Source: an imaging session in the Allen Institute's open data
# The neurons that answer a missing stimulus rise whenever the motion pauses

In this mouse, leaving one moving grating out of a long, regular series raised the activity of nearly a third of the neurons recorded in visual cortex. The response was slow, large and present on almost every occasion when the animal was at rest. It looks like a cortex noticing that something expected has failed to happen.

The rest of the session suggests a more mechanical account. These neurons were held down by the repeated grating, and about half of them preferred slow stripes to fast ones. When the motion ended they climbed, whether or not a stimulus was due, and seemed to overshoot their resting level. Meanwhile, gratings that did break the pattern drew little extra response until the second half of the series. Recent stimulation and the animal's state can account for most of what this circuit did, with two remainders that could still be expectation.

## The circuit and the experiment

Primary visual cortex (V1) receives the thalamus's report of the retinal image and exchanges signals with the neighbouring lateromedial area (LM). Predictive-coding theories propose that such circuits learn regularities and signal violations of them. The main alternative is adaptation: heavily used pathways weaken, so anything different stands out.

The recording, from the Allen Institute's OpenScope programme, followed 2,108 neurons for 73 minutes in a 109-day-old male mouse. Four depths were imaged in each area, 50 to 389 µm in V1 and 66 to 412 µm in LM, about 9.5 times a second. The calcium indicator, jGCaMP8s, was targeted to cell bodies and expressed under a general neuronal driver, Snap25, so excitatory and inhibitory cells cannot be told apart. Activity is given as percentage change in fluorescence (ΔF/F).

The mouse watched passively. In the 27-minute **oddball block**, one grating drifting at 50 degrees a second, the standard, appeared for 0.37 s every 0.70 s. Among 2,134 standards were 35 each of four deviants: a grating turned by 45°, one turned by 90°, a stationary grating, and an omission. Identical **mixed blocks** before and after showed 14 directions, the stationary grating and a blank equally often, at the same rhythm. A later **irregular block** showed the standard after unpredictable gaps. The mouse also saw a rapid grating sequence, a continuous grating of varying speed, a noise film and small patches on a grey screen.

The cells were strongly visual: 77% distinguished among grating directions, and responses began about 0.1 s after onset. The mouse moved on its wheel for only 13% of the session, in slow, jerky bouts that I will call running. Comparisons between blocks use periods when it was still and its pupil small.

## 1. A third of the neurons rise during an omission

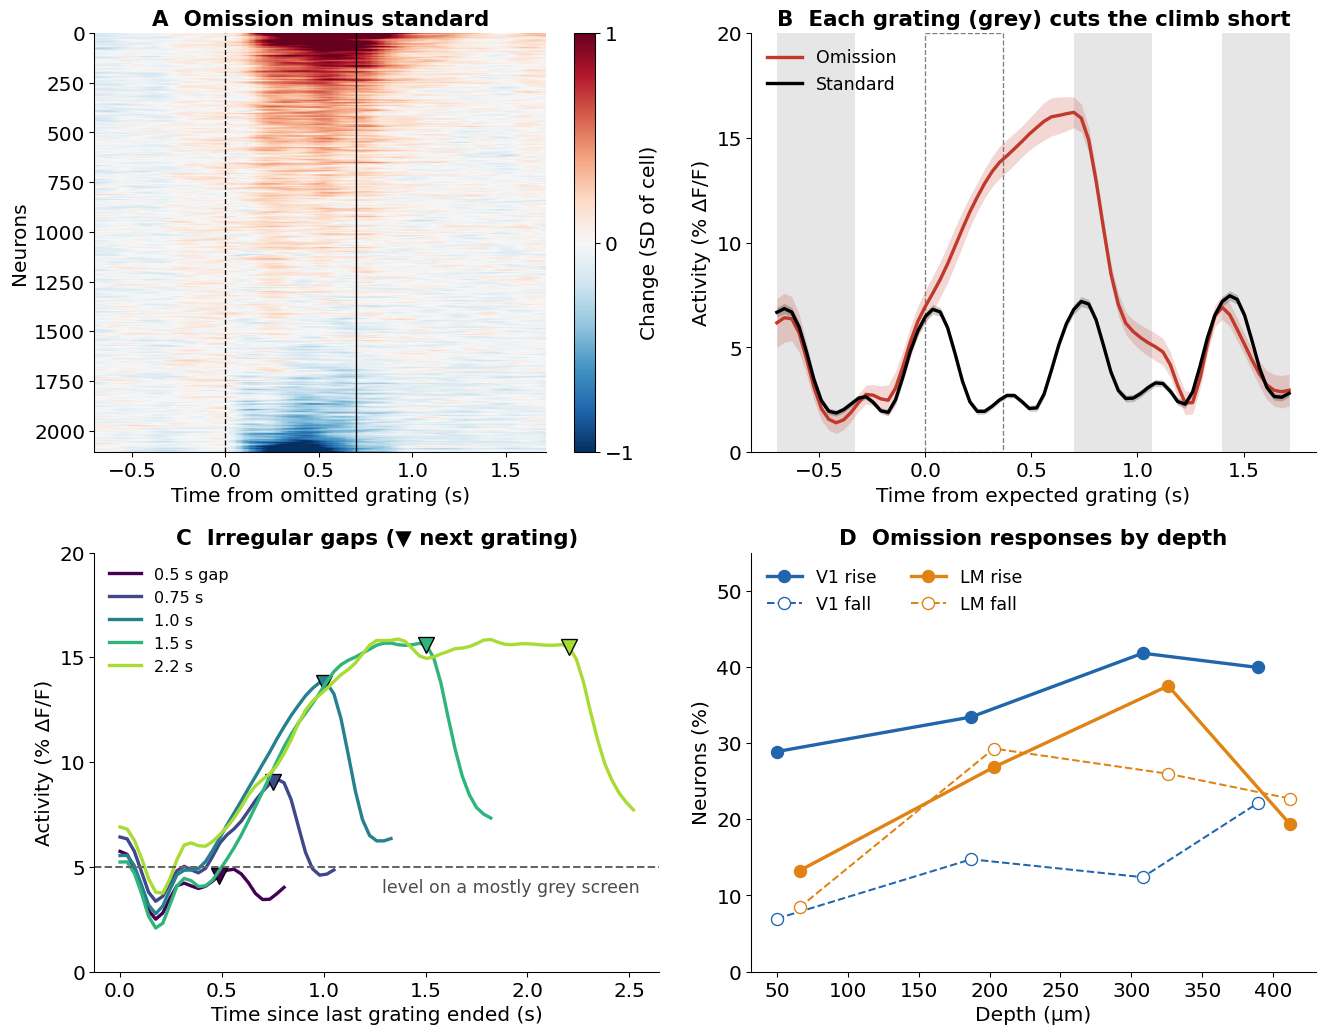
When a grating was omitted, 666 neurons (32%) became more active than during nearby standards, and 384 (18%) became less active. I will call the first group omission cells. Ordinary standards treated as if they were omissions produced a rise in fewer than 1% of cells. Of the cells picked on half the omissions, 99% also rose on the other half; panel A likewise shows trials that played no part in ordering the cells.

The rise outweighed the fall, mainly in V1. Averaged over every neuron, activity 0.25 to 0.7 s into an omission was 6.5%, against 4.4% for a standard and 4.6% and 3.7% for the two turned gratings. Omission cells were commoner in V1 (37%) than in LM (25%), and commonest just deeper than 300 µm in both areas, at 42% and 38% (panel D).

The exact fraction depends on how weak a response is allowed to count. The median omission cell rose by 8 percentage points, and 143 cells rose by more than 15. Removing all the glow from surrounding tissue left 24% of neurons responding, and a conservative estimate of spiking left 17%. Omissions brought no pupil dilation, running or extra eye movement, so a general startle is an unlikely source. The timing of the response points to a better one.

## 2. The rise is timed from the last grating, and seems to overshoot

The climb began about 0.2 s after each grating ended, before the next was due. On ordinary trials the next grating knocked it down. On omission trials it carried on, with no visible kink at the expected moment (panel B). The cells in that panel were chosen independently, for rising during the irregular block, and their summed activity picked out 24 of 25 omissions in the resting mouse.

A regular rhythm was unnecessary. In the irregular block, omission cells followed nearly the same curve in every gap, and the gap's length only set where the curve was cut off (panel C). Their fluorescence levelled out after about 1.2 s and stayed there through gaps of 2.2 s. Across all neurons, the rise in irregular gaps closely matched the rise in omissions (correlation 0.75).

Each cell had its own pace. Among 256 strong responders, the middle 80% reached half height between 0.40 and 0.76 s after the grating ended, and they kept roughly the same order in the irregular block (rank correlation 0.47). The population therefore carries information about how long the screen has been blank. Such ramps have been described in mouse visual cortex by Nitzan and Buzsáki (2025), who invoke rebound and temporal expectation, and by Huang and colleagues (2026), who attribute them to relaxation from the previous stimulus.

Here the cells appeared to do more than relax to a resting level. Their plateau was 15.6%, three times the 5.0% they showed when the screen stayed mostly grey for minutes, and 93% of them exceeded that grey-screen level. The comparison is imperfect, because the grey period came about 20 minutes later and included small patches elsewhere in the visual field. Still, it suggests a rebound. My guess is that sustained suppression makes these cells, or their inputs, more excitable, and that a blank screen exposes the change.

## 3. Omission cells tend to favour slow or stationary stripes

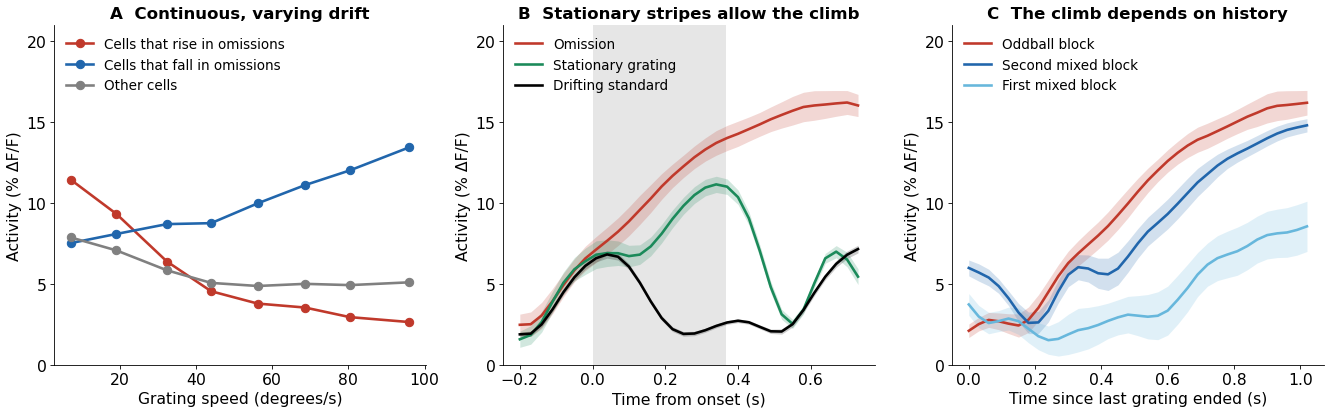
The continuous grating, which had the standard's orientation, gave an independent test of what controls these cells. The stripes stayed on the screen while their speed wandered, unrelated to the mouse's own movements. Omission cells averaged 10.2% in the brief spells when the stripes moved at less than 25 degrees a second and 2.8% above 75 degrees a second (panel A), following speed with a lag of about 0.1 s. Set against their grey-screen level of 5.0%, slow stripes raised them more than fast stripes lowered them. Cells that fell during omissions did the opposite, rising with speed from 7.9% to 12.5%.

Individually, 55% of omission cells were reliably less active at higher speeds, as were 32% of the cells that ignored omissions. Only 10% of omission cells were more active. Across all neurons, a stronger omission response went with a stronger dislike of speed (rank correlation −0.38), and the relation had the same sign at all eight imaging sites.

The stationary grating fits the same picture. It has the standard's contrast and orientation, yet it let the climb continue to 9.6%, compared with 2.5% under the drifting standard and 13.3% during an omission (panel B). In the mixed blocks, the stationary grating beat all 14 moving ones for 29% of omission cells and 13% of other cells, where an even split would give 7%.

Motion as such did not silence these cells, and 84% of them were tuned for direction. In the mixed blocks the average direction left them at 4.0%, against 8.6% in a blank, but each cell's best direction, identified in the rapid sequence, gave 10.3%. The blank beat all 14 directions in only 32%. Cells that fell during omissions mostly preferred orientations near the standard's (65%, against 41% of omission cells). Which group a neuron joins therefore probably depends in part on which grating is repeated.

Muzzu and Saleem (2021) argued that V1 responses to a sudden halt in visual flow can be explained by a preference for slow motion. This session links that kind of preference to the response to a blank screen. A plausible mechanism is that fast, full-field motion recruits broad inhibition, which wins in cells that receive little matching excitation. Inhibition was not measured, and the preference could be inherited from the retina or thalamus. The relation is also incomplete: 45% of omission cells showed no reliable decline with speed.

## 4. Recent history changes the climb

If a blank only released the cells, all blanks of equal length would be alike. They were not (panel C above). In the first mixed block, at the start of the session, the independently chosen cells reached 8% after one second of blank screen, although that estimate rests on only 14 very variable blanks. In the second mixed block, with exactly the same stimulus sequence, they reached 15%. The change may have come early, since omissions in the first four minutes of the oddball block already drew a full-sized climb.

The climb was fastest in the oddball block. It reached half height 0.46 s after the grating ended, compared with 0.58 s in both the second mixed block and the irregular block, and it ended at a similar level, 16%. Across all neurons, 151 were reliably more active in oddball omissions than in the later mixed-block blanks, and 101 were less active. The earlier climb is the best evidence here that expectation contributes to the omission response.

Other observations weaken that reading. The first omission, only 19 s into the oddball block, already drew 12.9%, near the block's average of 14.7% for the same time window. The climb did not grow reliably through the block or with the number of standards since the last deviant. In the irregular block it was steeper when gratings had just come close together: 7.6 points after short preceding gaps and 5.1 after the longest. After gaps no longer than the oddball block's, it reached half height at 0.49 s, nearly as early, with no rhythm to predict from.

I favour the idea that dense repetition of one grating tires the suppressing pathway and so lets the cells escape sooner. A simple afterimage of the standard found no clear support, because the extra oddball activity resembled the response to stationary stripes no more than chance allowed. One session with a fixed block order cannot separate fatigue from expectation.

## 5. The standard fades by half, and deviants gain little until late

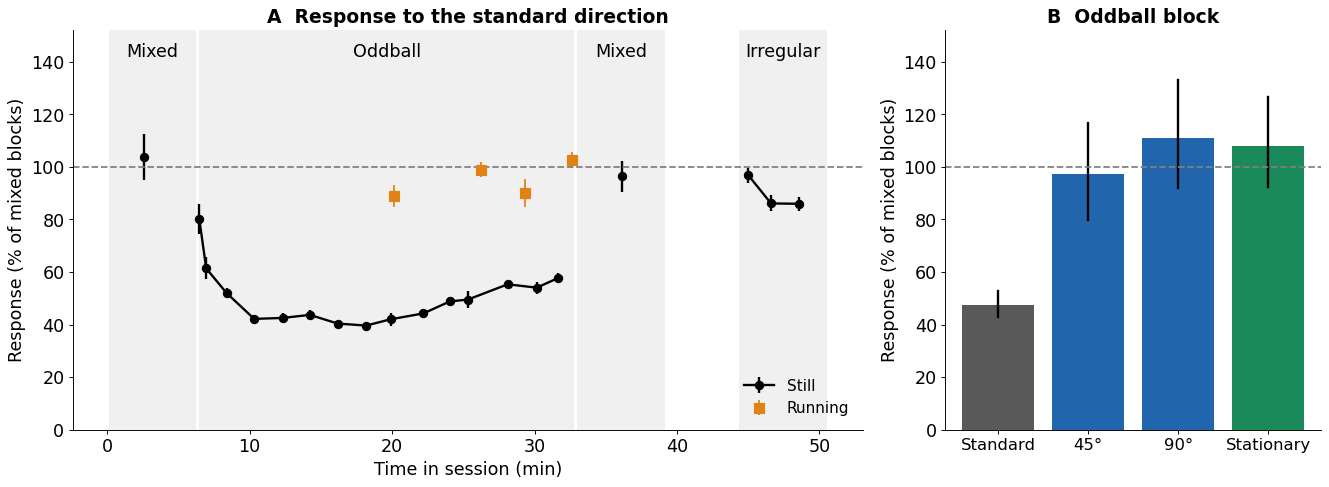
The 164 neurons that favoured the standard's direction in the rapid sequence adapted over minutes (panel A). Relative to the same grating in the mixed blocks, their estimated spiking was 80% in the first 14 s of the oddball block, 61% over the rest of the first minute and 41% from the third to the thirteenth minute. A single deviant did not reset them.

Then, after the block's first sustained running, their response grew again, reaching 56% in the last four minutes at a similar pupil size. This need not be recovery from adaptation, because spiking in the rest of the population also rose by a third. During running itself the response was 92% of the resting, unadapted value, so a change of state could hide almost the whole loss. Adaptation was still present underneath, since running raised the mixed-block response to 153%.

More than two thousand repetitions left little lasting loss. The response averaged 96% in the second mixed block and 90% in the irregular block, where the standard was again the only grating but came less often. A slowly accumulating, reversible weakening of the active pathway would produce this pattern.

Averaged over the block, cells tuned to the deviants responded about as they did in the mixed blocks (panel B): 97% for the 45° grating, 111% for the 90° grating and 108% for the stationary one. Each 95% interval spanned roughly 20 points either way and included 100%. Measuring the rise in fluorescence from just before the stimulus gave 124% for the 90° grating, mostly from deeper cells.

Those averages hide a change. Taken together, the three deviants drew 97% in the first half of the block and 127% in the second (95% interval 112 to 142), with the largest gain in deeper cells. In the following mixed block the same gratings drew 105%. Because the response to the standard grew over the same period, a passing rise in general responsiveness is at least as plausible as a slowly learned signal of surprise.

Gallimore, Ricci and Hamm (2023, preprint) found enhanced responses to deviants in the upper layers of V1. Upper V1 in this mouse shared the late rise but showed no enhancement for the turned gratings over the block as a whole. Deviants stood out mainly because the standard had faded.

## 6. The resting cortex dips twice for every grating

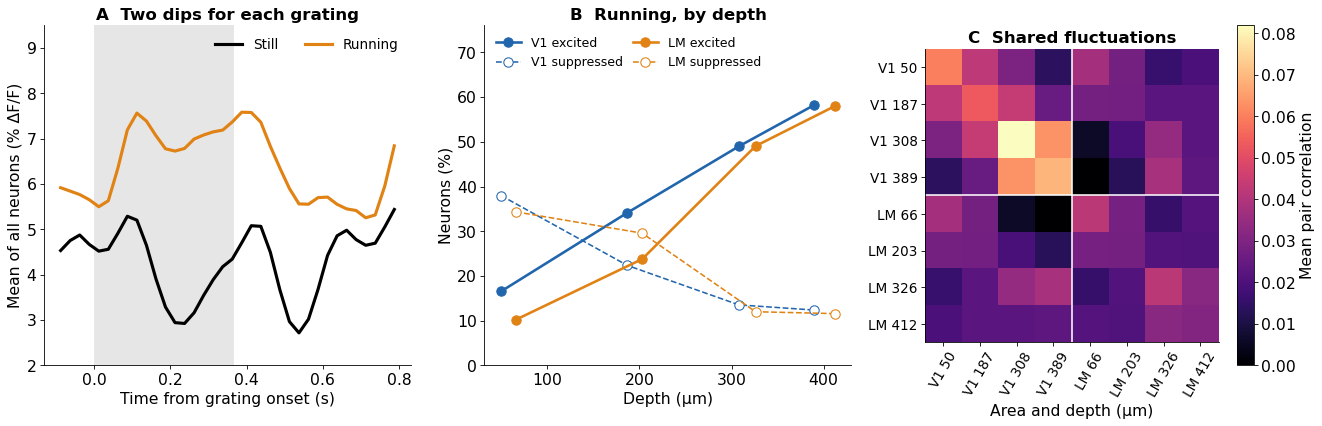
In the still mouse, the largest features of the population's response to a standard were two dips (panel A). Mean activity peaked weakly at 5.3%, fell to 2.9% about 0.22 s after the grating appeared, and recovered. It fell again to 2.7% about 0.17 s after the grating vanished, then rebounded. Both dips occurred in both areas. The second fell within a span of 0.08 s at all eight sites.

The rebound arrives just before the next grating and could pass for anticipation. But it also appeared in long irregular gaps, about 0.3 s after the grating ended. It was much weaker in the first two minutes of the session and established by the sixth, which could reflect either exposure or the long running bout in between.

Running changed the shape. Activity stayed above its starting level throughout the grating, and the rebound disappeared. The slow climb of omission cells also shrank, from 6.6 to 3.7 points in irregular gaps, partly because it started higher. The shrinkage was less clear in the first mixed block, where the climb was already weak.

Mouse visual cortex can enter a state-dependent 3 to 5 Hz rhythm that involves the thalamus (Nestvogel and McCormick, 2022). Each appearance and disappearance of a grating may set off one cycle of inhibition and rebound in that loop. The stimulus changes were themselves about a third of a second apart, however, so this recording cannot establish an intrinsic oscillation.

## 7. Depth sets how cells follow the animal's state

Running acted very differently near the surface and at depth, and almost identically in the two areas (panel B). At the shallowest sites, 14% of neurons were excited and 36% suppressed. Near 200 µm the groups were balanced, at 30% and 26%. At the deepest sites, 58% were excited and 12% suppressed. Estimated spiking rose 1.7- to 2-fold in the deepest cells and fell by 10 to 23% in the shallowest.

The deeper half of the population gained more than the upper half in all 12 running bouts, and the gain survived removal of surrounding glow. The suppression at the surface is less secure: mean raw fluorescence there hardly changed, and during half a minute of running in the noise film the shallowest cells gained too. The pupil was about 75% wider during running, so movement and arousal cannot be separated.

Depth also organised trial-to-trial fluctuations in the still mouse (panel C). The shallowest LM cells varied together with the shallowest V1 cells (mean pair correlation 0.038) and not at all with the deepest (−0.001). LM cells at 326 µm showed the reverse pattern, 0.016 and 0.038, although the deepest LM cells followed all V1 depths equally, at about 0.02. Accounting for pupil size or surrounding glow weakened these correlations without abolishing the pattern. Upper and deeper cells may receive different state-related inputs, each shared between the areas.

Sideways distance mattered much less. Cells within 20 µm of each other were somewhat alike in direction tuning and omission response, which shared light could partly explain. Beyond that, both similarities were close to zero and changed little with distance. Omission cells are scattered among the cells that the standard excites.

## What this adds up to

In this one mouse, a repeated moving grating drove the neurons tuned to it and held down many of their neighbours. Removing or slowing the motion reversed the balance, and the released cells produced a strong signal that something was missing. Downstream areas could use that signal even if no prediction went into making it. Whether expectation supplies the final tenth of a second of speed in the oddball block, or the late growth of responses to deviants, remains open. Testing it would need regular, irregular and mixed sequences with the same average rate of stimulation, shown in alternating order.

